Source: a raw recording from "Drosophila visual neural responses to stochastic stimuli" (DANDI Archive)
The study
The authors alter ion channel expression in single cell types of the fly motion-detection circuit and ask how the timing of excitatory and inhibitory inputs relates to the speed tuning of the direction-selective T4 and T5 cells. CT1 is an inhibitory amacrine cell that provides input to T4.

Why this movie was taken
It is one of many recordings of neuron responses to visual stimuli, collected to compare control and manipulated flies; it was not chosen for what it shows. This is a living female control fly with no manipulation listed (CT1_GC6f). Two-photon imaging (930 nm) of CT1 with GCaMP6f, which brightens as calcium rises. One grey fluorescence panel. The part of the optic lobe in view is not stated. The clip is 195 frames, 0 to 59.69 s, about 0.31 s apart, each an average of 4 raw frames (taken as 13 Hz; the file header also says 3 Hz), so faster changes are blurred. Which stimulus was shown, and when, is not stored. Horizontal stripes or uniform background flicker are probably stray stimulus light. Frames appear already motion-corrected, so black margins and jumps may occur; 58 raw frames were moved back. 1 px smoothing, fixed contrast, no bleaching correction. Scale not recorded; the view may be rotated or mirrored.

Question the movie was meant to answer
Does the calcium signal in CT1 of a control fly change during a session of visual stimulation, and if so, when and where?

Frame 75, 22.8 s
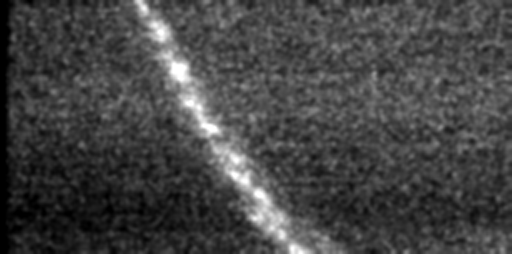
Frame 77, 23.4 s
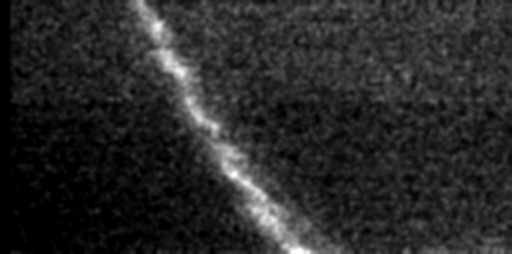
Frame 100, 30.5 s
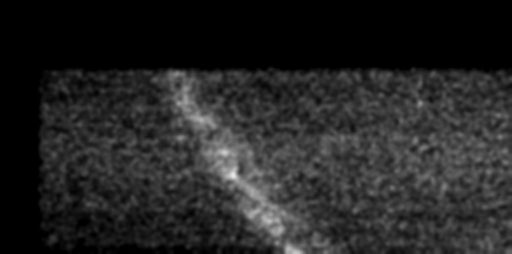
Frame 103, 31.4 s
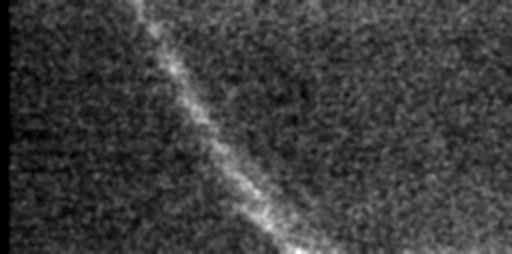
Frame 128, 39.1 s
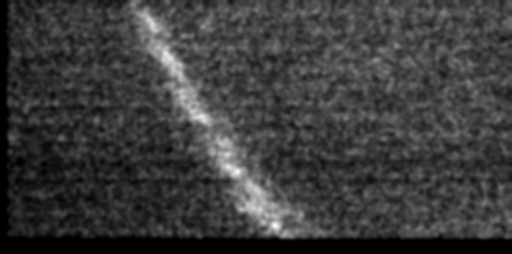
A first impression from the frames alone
CT1 terminals share two seconds-long calcium rises that do not follow the stimulus blocks. The frames and earlier measurements show the whole layer climbing from about 22.2 s to roughly twice its usual level above haze at 24.0 s and fading by about 30 s. It rises again from about 56 s to about 80% above usual and is still raised when recording ends. From other work, CT1 terminals act almost independently, one per column, and GCaMP6f decays in well under a second. A rise shared by many columns for seconds is therefore not expected from brief columnar inputs. The first rise starts in an unstriped block and outlasts it, while the second starts inside a striped block, and other blocks of both kinds lack a comparable rise. Inference: the fly's state (arousal, walking, aminergic modulation) or a slow depolarization of the whole cell could set calcium across CT1. Slow depth drift remains the main rival. My notes reported no similar doubling in two other control flies, so it may be a rare state.

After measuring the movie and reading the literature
A normally local neuron brightens as a whole
In one control fly, all the visible terminals of the CT1 visual neuron brightened together twice within a minute, by roughly 1.4 to 1.9 times for several seconds and not at a fixed point of the stimulus blocks, but a small focus change or an unlogged stimulus could still be the cause.

CT1 is a single, very large inhibitory cell whose lobula terminals have OFF receptive fields only about 5 degrees wide (PMC8371135). Rises shared by every visible terminal for seconds are therefore worth checking.

What could not be tested comes first. No stimulus log, behaviour film, second colour or depth stack is available, so the cause cannot be settled, and one check came out partly against a pure calcium reading.

The observation itself holds: 2 rises in 1 fly. In main, signal above haze leaves its usual range at about 22 s, reaches +109% at 24.0 s and decays with a time constant of 3.9 s; it rises again from 56.0 s to +84% at 56.9 s and is still raised when the clip ends. All 12 of 12 segments take part, with gains of 1.4-1.9.

Simple artefacts are unlikely. Background changes by about 10%. Lateral shift has far too small an effect. Averaging four raw frames cannot make rises lasting seconds.

Focus remains a serious rival. Scaling the quiet image explains 93% and 90% of the pattern during the rises, but the leftovers agree between rises (r = 0.72, null 95th percentile 0.38) and favour the layer's axis; the layer is slightly narrower. A repeatable focus step, or unequal calcium gain among terminals, would do this. Against focus, spots do not sharpen and shift plus sharpening explain only 11% and 17% of the leftover.

The rises do not sit at one point in the alternating blocks: one starts before stripes, the other after. Block phase is nevertheless borderline, at the null's 95th percentile, and block content is unknown.

Repetition is weak. Neither of 2 other controls shows it, and none of 5 other movies shows a doubling. One cacophony-RNAi fly has a partial step of about 1.45x in 10 of 11 spots of one row and 12 of 20 to its left. Its onset, 1.5 s after stripes, resembles the second rise in main and favours the stimulus rival as much as mine.

My commitment: probably a real shared calcium rise (65%), with the fly's state the leading but untested cause (40%). The nearest result I opened is the walking-linked rise across GABAergic neurons (PMC10168698); what would be new is seeing it in CT1 terminals. The source paper could not be opened; its abstract does not mention it. The first reader's observation stands; its state explanation is inference. The decisive step is to align all CT1 recordings to the logged stimuli, then image with a red marker while filming the fly.

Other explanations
1. Focus (depth) change, about 30% (raised after the check). For: one channel; a motion event just before the first rise; shared leftover pattern and narrower layer. Against: spot sharpness does not increase (0.325 against 0.358), leftover not aligned with sharpening (r -0.05, 0.10), and an excursion in rec_15983052 that I take, without proof, to be focus loss lowers pattern r to 0.64. Unequal calcium gain among terminals would also give a repeatable leftover.
2. A particular stimulus content shared by all columns, about 20%. For: stimulus identity not stored; 2 of 3 onsets 1.5-1.8 s after stripe onset; block phase borderline. Against: the first rise begins before the stripes and fades through the block; the other striped blocks show no doubling.
3. Slow whole-cell depolarisation without a behavioural state change, about 5%; not separable here.
4. Laser, detector, registration or display scaling, below 5%.

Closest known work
Nearest opened: PMC10168698 (passages). Calcium in GABAergic, cholinergic, glutamatergic and aminergic neurons rises brain-wide during walking. Same: shared rise including an inhibitory class. Differs: whole-brain light field, not CT1, behaviour measured. Left as new: a shared rise in the terminals of CT1 itself, at 2 events in 1 fly and without behaviour.
PMC6395010 (opened, passages): global rise with walking, not grooming; also discharges in medulla columns and large waves along medulla and lobula, likely from excitation light. Differs: pan-neuronal, waves.
PMC8371135 (opened, passages): CT1 lobula terminals have OFF fields about 5 degrees wide; cites Meier and Borst 2019 for strong compartmentalisation. No shared rise in the passages read; octopamine agonist tested on Tm9, not CT1.
PMC9651947 (opened, passages): walking suppresses evoked responses in some visual projection neurons; opposite sign, other cells.
PMC13211874 (opened, passages): C2/C3 feedback inhibition; CT1 only mentioned.
Not read: Strother 2018 (sought under an id recalled from memory, PMC5776785, not in the open collection); Meier and Borst 2019 (not found).

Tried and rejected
Lateral shift: regression and shift-matched frames, rejected. Fixed block response: phase-folded variance against circular shifts, not above the null's 95th percentile in any of 5 movies, but equal to it in main; about six cycles only. Focus: width, sharpness, pattern and leftover tests give a mixed answer. My first draft's 'pattern unchanged' is withdrawn: leftovers agree at r 0.72. Bottom-right structure as independent reference: at the frame edge, follows motion only. rec_15983052 as counter-case: dropped, its pattern changes. Two late searches were refused.
Averaging and excerpting: 4-frame averaging (0.31 s) can blur onset and fast responses but cannot create rises lasting seconds. Frames moved back with black margins affect single frames, mostly in plain blocks, not these plateaus. The 60 s excerpt hides the end of the second rise and how often such rises occur.

